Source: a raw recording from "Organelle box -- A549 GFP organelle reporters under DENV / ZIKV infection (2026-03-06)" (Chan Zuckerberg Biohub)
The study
Live A549 human lung adenocarcinoma cells, each well carrying one GFP-tagged organelle marker (MAP4, TOMM70, VPS35, ATG101, ATP1B3 or PEX3), were imaged in 3D every 6 h on a spinning-disk confocal in two uninfected wells, one Dengue-infected well and one Zika-infected well. The collection was made to record organelles and label-free cell structure over time with and without infection.

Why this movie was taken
It is one of 17 uninfected fields with this marker, a baseline for the infected wells; it was not chosen for any event. Left: GFP-tagged ATG101, a marker for autophagosome formation sites, as a maximum projection that may not span the cells' whole depth (reduced in size, gamma 0.7, fixed contrast; the brightest parts can saturate). Right: label-free phase reconstructed from brightfield, one plane. 0.353 µm per pixel. Only 4 frames, at 0, 6, 12 and 18 h after the first frame; cells can move, divide or detach unseen between them. No correction for bleaching, drift or focus was added. No nuclear, membrane or infection channel is shown.

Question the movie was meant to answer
Without virus, how are the ATG101 signal and the cells' shape, number and arrangement distributed, and do they change over 18 h?

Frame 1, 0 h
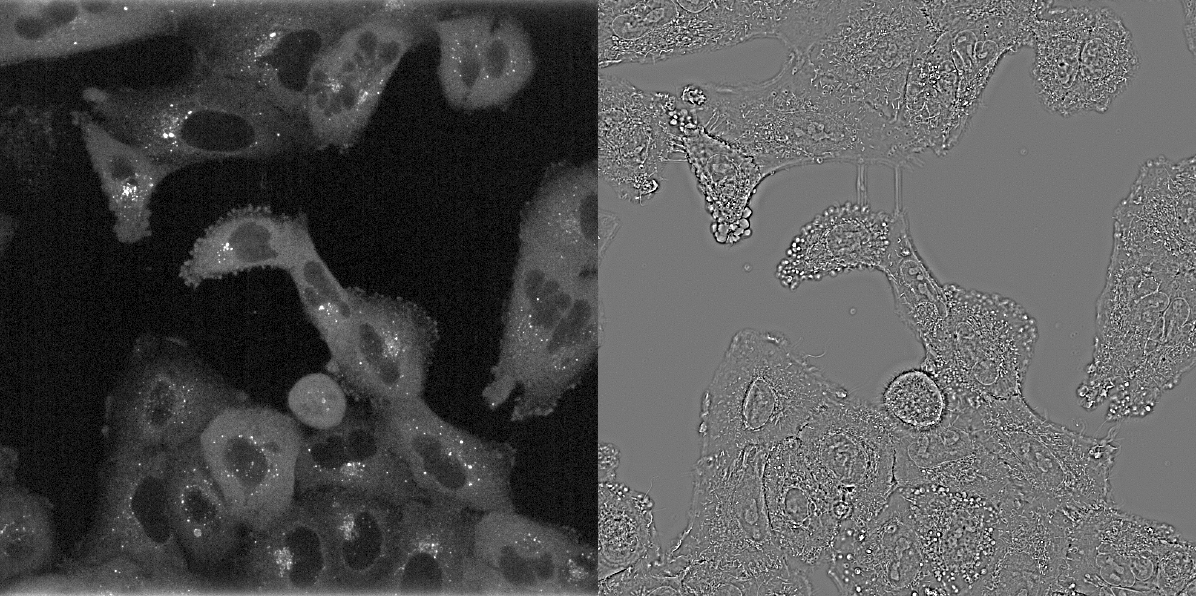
These A549 lung adenocarcinoma cells carry GFP on ATG101, which binds and stabilises ATG13 within the ULK1–ATG13–FIP200 complex [PMC3330011]. In other work, nutrient-rich cells keep much of this complex dispersed in the cytosol with its activity restrained by mTORC1; starvation or stress lets it gather at ER-associated sites where autophagosomes begin. Without virus, the movie asks how much of this assembly is routine, and how the culture itself changes over 18 h.

At the start, most cells hold a diffuse cytoplasmic ATG101 pool that is weaker in their nuclei, plus puncta often clustered beside the nucleus. One spread cell at the edge of the upper island is almost unlabelled, so it probably does not express the reporter; it lacks bright puncta too, which argues that most bright spots elsewhere are tagged protein rather than autofluorescence. Basal autophagy initiation fits, though GFP aggregates remain possible and one image cannot give flux. Diffuse brightness differs between neighbours, probably through expression or cell thickness.

The cells form flattened islands separated by open substrate, with thin strands bridging one gap and knobbly, perhaps blebbing or retracting, margins on several cells. Several cells have multiple or lobed nuclear compartments, plausible in this cancer line. One rounded cell, about 19 µm across, has nearly uniform signal and no clear nuclear exclusion, suggesting mitosis with the nuclear envelope open, although rounding before detachment remains possible. It holds few bright puncta, as expected if autophagy initiation is repressed in mitosis [PMC7138195].

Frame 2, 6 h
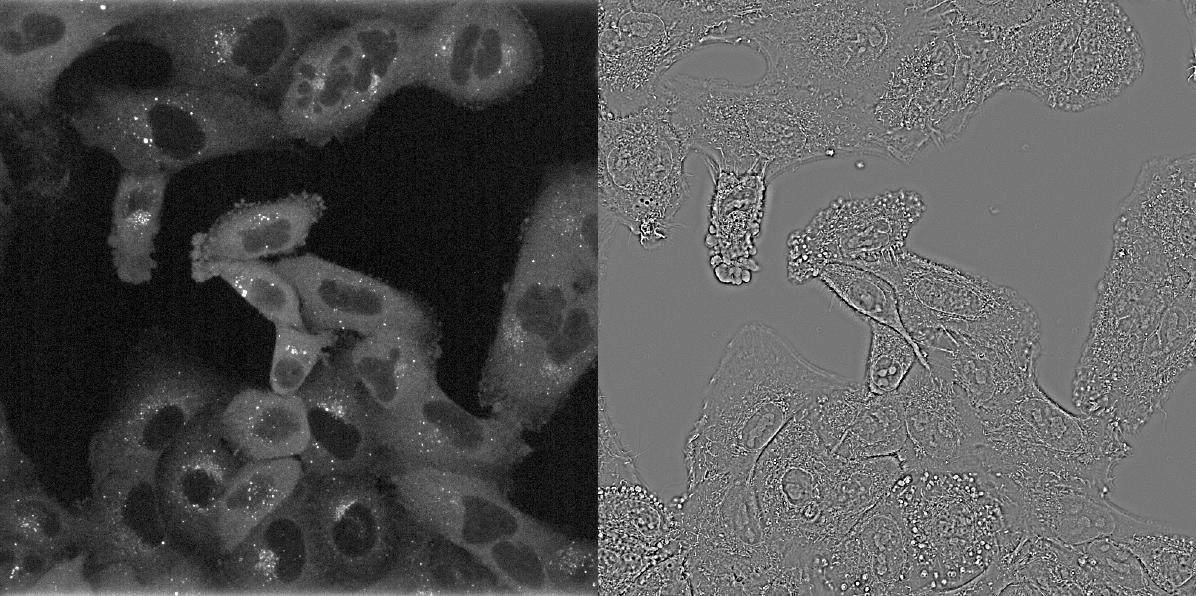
The culture keeps growing and rearranging, from roughly 25 to 30 recognisable cells, while ATG101 shows no field-wide shift toward assembly. The rounded cell is gone, and two small neighbouring cells with similar signal now lie near its former place, one wedged below the curved blebbing cell and the other just above the lower island. Both have a single compact nucleus that again excludes ATG101, so they are probably its daughters. This favours mitosis over detachment, though the division itself fell between frames. In the lower island, two bright cells now sit where one was prominent. Together they cover about the same 900 µm² as that cell did, so a second division is likely, though migration remains possible.

The cells also move: the curved blebbing cell has reoriented with its knobbly margin intact, so it probably remodels its cortex rather than dying. The thin strands across the gap are gone, the upper-right cell now joins its neighbour more broadly, and the right-hand island has made first contact with the lower one.

Most cells keep a cytoplasmic pool and perinuclear puncta. The probable daughters carry more bright puncta than the rounded cell did, consistent with initiation resuming after mitosis. That fits continuing basal autophagy initiation, but in other work ATG13 stays at such a site for only about 3 min [PMC7138195], so spots sampled 6 h apart are unlikely to be the same ones.

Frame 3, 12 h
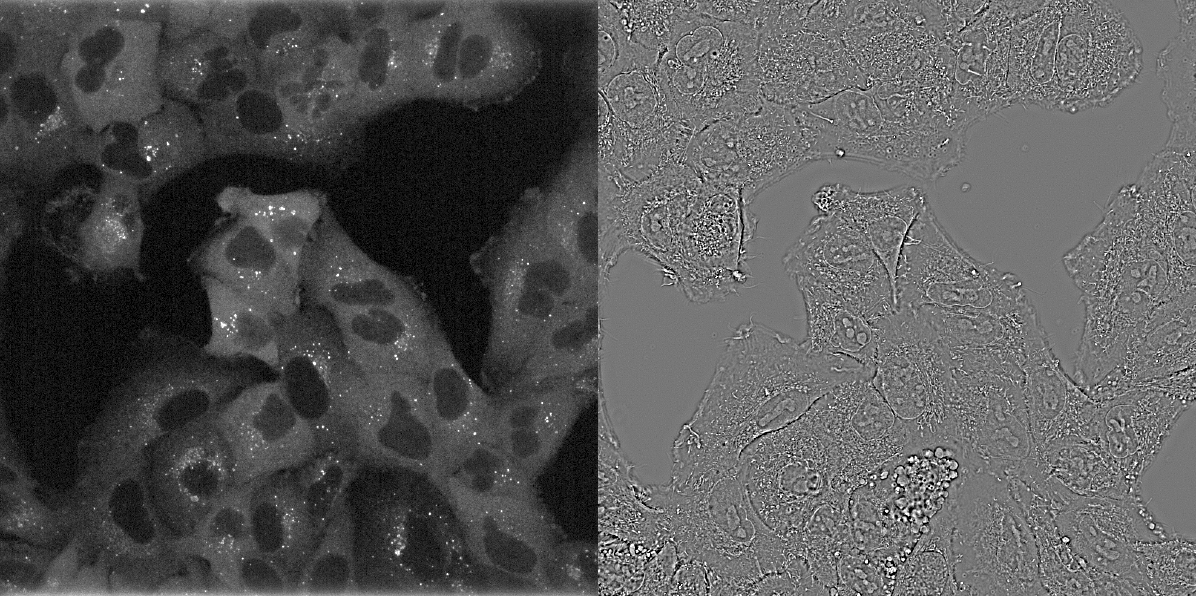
The epithelial cells spread, multiply and knit into more continuous islands, while ATG101 keeps its diffuse pool and perinuclear puncta with no evident field-wide surge. The upper island has closed its internal gap: about five cells now pack its far end where one broad labelled cell and the gap had been. That is too many for division alone, so cells probably also migrated in from outside the field. A thin lamella from this island just reaches the central group.

That group is now flatter, with three cells and mostly smooth edges. The lower probable daughter is recognisable by its three round nucleoli. A cell with a larger, darker nucleus, probably the former blebbing cell, lies between it and the other bright cell, so the two daughters have apparently been pushed apart. The bright upper cell bears the one remaining knob. The loss of blebs supports reversible cortical remodelling, probably as adhesion and protrusion replace cortical contraction. The narrow cell hanging from the upper island has also lost its blebs and looks shorter and broader, still carrying a juxtanuclear ATG101 cluster.

One granular lower-island cell has gone the other way: its refractile bodies are larger and crowd an area roughly 20 µm wide, against about 35 µm at 6 h. They lie over a narrow nucleus with labelled cytoplasm and no bright ATG101 mass. Blebs on a contracting, perhaps dying cell, or swollen vesicles, could explain this; autophagy cannot be inferred.

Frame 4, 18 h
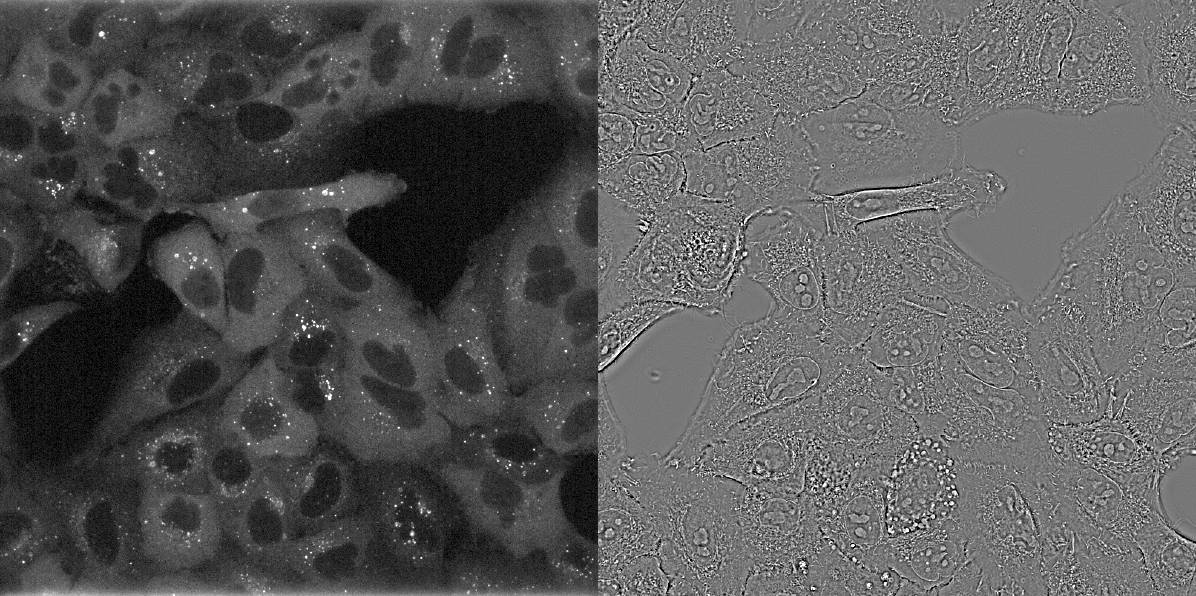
The epithelial cells have joined the central group broadly to the upper island and narrowed the open substrate, through migration, spreading and probably division; cell-free area fell from about 22% to 14% in these 6 h. Of the three central cells, the two brighter ones, with weaker nuclear exclusion and large ATG101 puncta, are plausibly the earlier daughters. Already separated at 12 h, they have now diverged in shape. One stretches along the upper island's edge with a broad tip in the gap, consistent with protrusive migration. The other, still marked by its three round nucleoli, is oval beside the larger-nucleus cell.

Below them, where one dim cell had a large nucleus, two smaller nuclei now lie close together, each with a bright juxtanuclear cluster. An unseen division is likely, though migration could explain it.

In the granular cell's place, the refractile bodies are smaller and again form a ring, around a nucleus-containing cell with cytoplasmic ATG101. If this is the same cell, it contracted and then spread again, which weakens the dying-cell reading and fits reversible blebbing, unless debris surrounds a live neighbour.

Clusters differ between cells, but bright puncta still average about six per cell, as at 0 h. ATG101 therefore shows no field-wide surge over 18 h, consistent with routine basal assembly; flux remains unknown.

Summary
These uninfected A549 cells keep a diffuse cytoplasmic ATG101 pool, which their nuclei mostly exclude, plus puncta often clustered beside the nucleus. In other work, ATG101 stabilises ATG13 in the ULK1 complex [PMC3330011], which gathers where autophagosomes begin, so the pattern fits basal initiation. A nearly unlabelled cell lacks bright puncta, so autofluorescence probably explains few of them; aggregates remain possible.

At 0 h the cells form separate islands, several have knobbly margins, and one cell is rounded with nearly uniform signal, suggesting mitosis. By 6 h it is gone and two small neighbours with compact, ATG101-excluding nuclei lie nearby, probably its daughters; a second bright pair suggests another division. By 12 h the upper island has closed its internal gap, helped by cells probably arriving from outside the field, and most central margins are smoother, consistent with spreading replacing cortical contraction. The two probable daughters then lie apart. By 18 h the central group meets the upper island broadly, one probable daughter has stretched along its edge, and paired small nuclei hint at another division. Growth, spreading and migration rearranged the culture, while the general ATG101 pattern persisted.

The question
The movie answers this largely for this field. All four frames show cytoplasmic ATG101 with perinuclear and scattered puncta, variable between cells. Median ATG101 brightness in the cells is nearly constant, and bright puncta stay near six per cell (about 6.2, 5.7, 5.4 and 5.7). Per unit cell area they rise by about a fifth as cells crowd together, so this is not a field-wide surge. The arrangement clearly changes: cell-free area falls from about 37% to 31, 22 and 14%. The right-hand and lower islands touch by 6 h, and a thin lamella reaches the central group by 12 h. Hand counts give roughly 25, 30, 39 and 46 cells, including some cut by the field edge; division is inferred from frame pairs, and immigration contributes. Two other uninfected fields, one in each well, also fill in without an abrupt change in puncta. Bleaching is uncorrected and the projection may miss depth, so subtle changes remain open. In other work ATG13 puncta last about 3 min [PMC7138195], so six-hour sampling cannot reveal their lifetimes or flux.

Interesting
Some cells hold many nuclear compartments. One in the right-hand island resembles itself in all four frames; a similar cell in the upper island has many small compartments through 12 h, but at 18 h its likely counterpart has one larger and several small ones. They may be viable polyploid or micronucleated cells. Persistence is fairly sure only for the first, and the cause is unknown; DNA and lamin labels with faster imaging would test it.

The probable daughters keep bright diffuse signal and carry large puncta at 6, 12 and 18 h, whereas the rounded cell had few bright ones. Initiation is repressed in mitosis and resumes afterwards in other work [PMC7138195]; high GFP-ATG101 could instead favour aggregation. Confidence is low. Puncta size could be compared with expression level, colocalisation with FIP200 and WIPI2, and response to ULK1 inhibition.

A lower-island cell is ringed by small refractile bodies at 0 and 6 h; larger ones crowd a smaller area at 12 h, and smaller ones ring a nucleus-containing cell again at 18 h, without matching ATG101 accumulation. Reversible blebbing with contraction and re-spreading fits best; lipid droplets, swollen endosomes or debris are possible. That the same cell persists is moderately likely; BODIPY, LAMP1 and a viability dye, imaged every few minutes, would separate these.

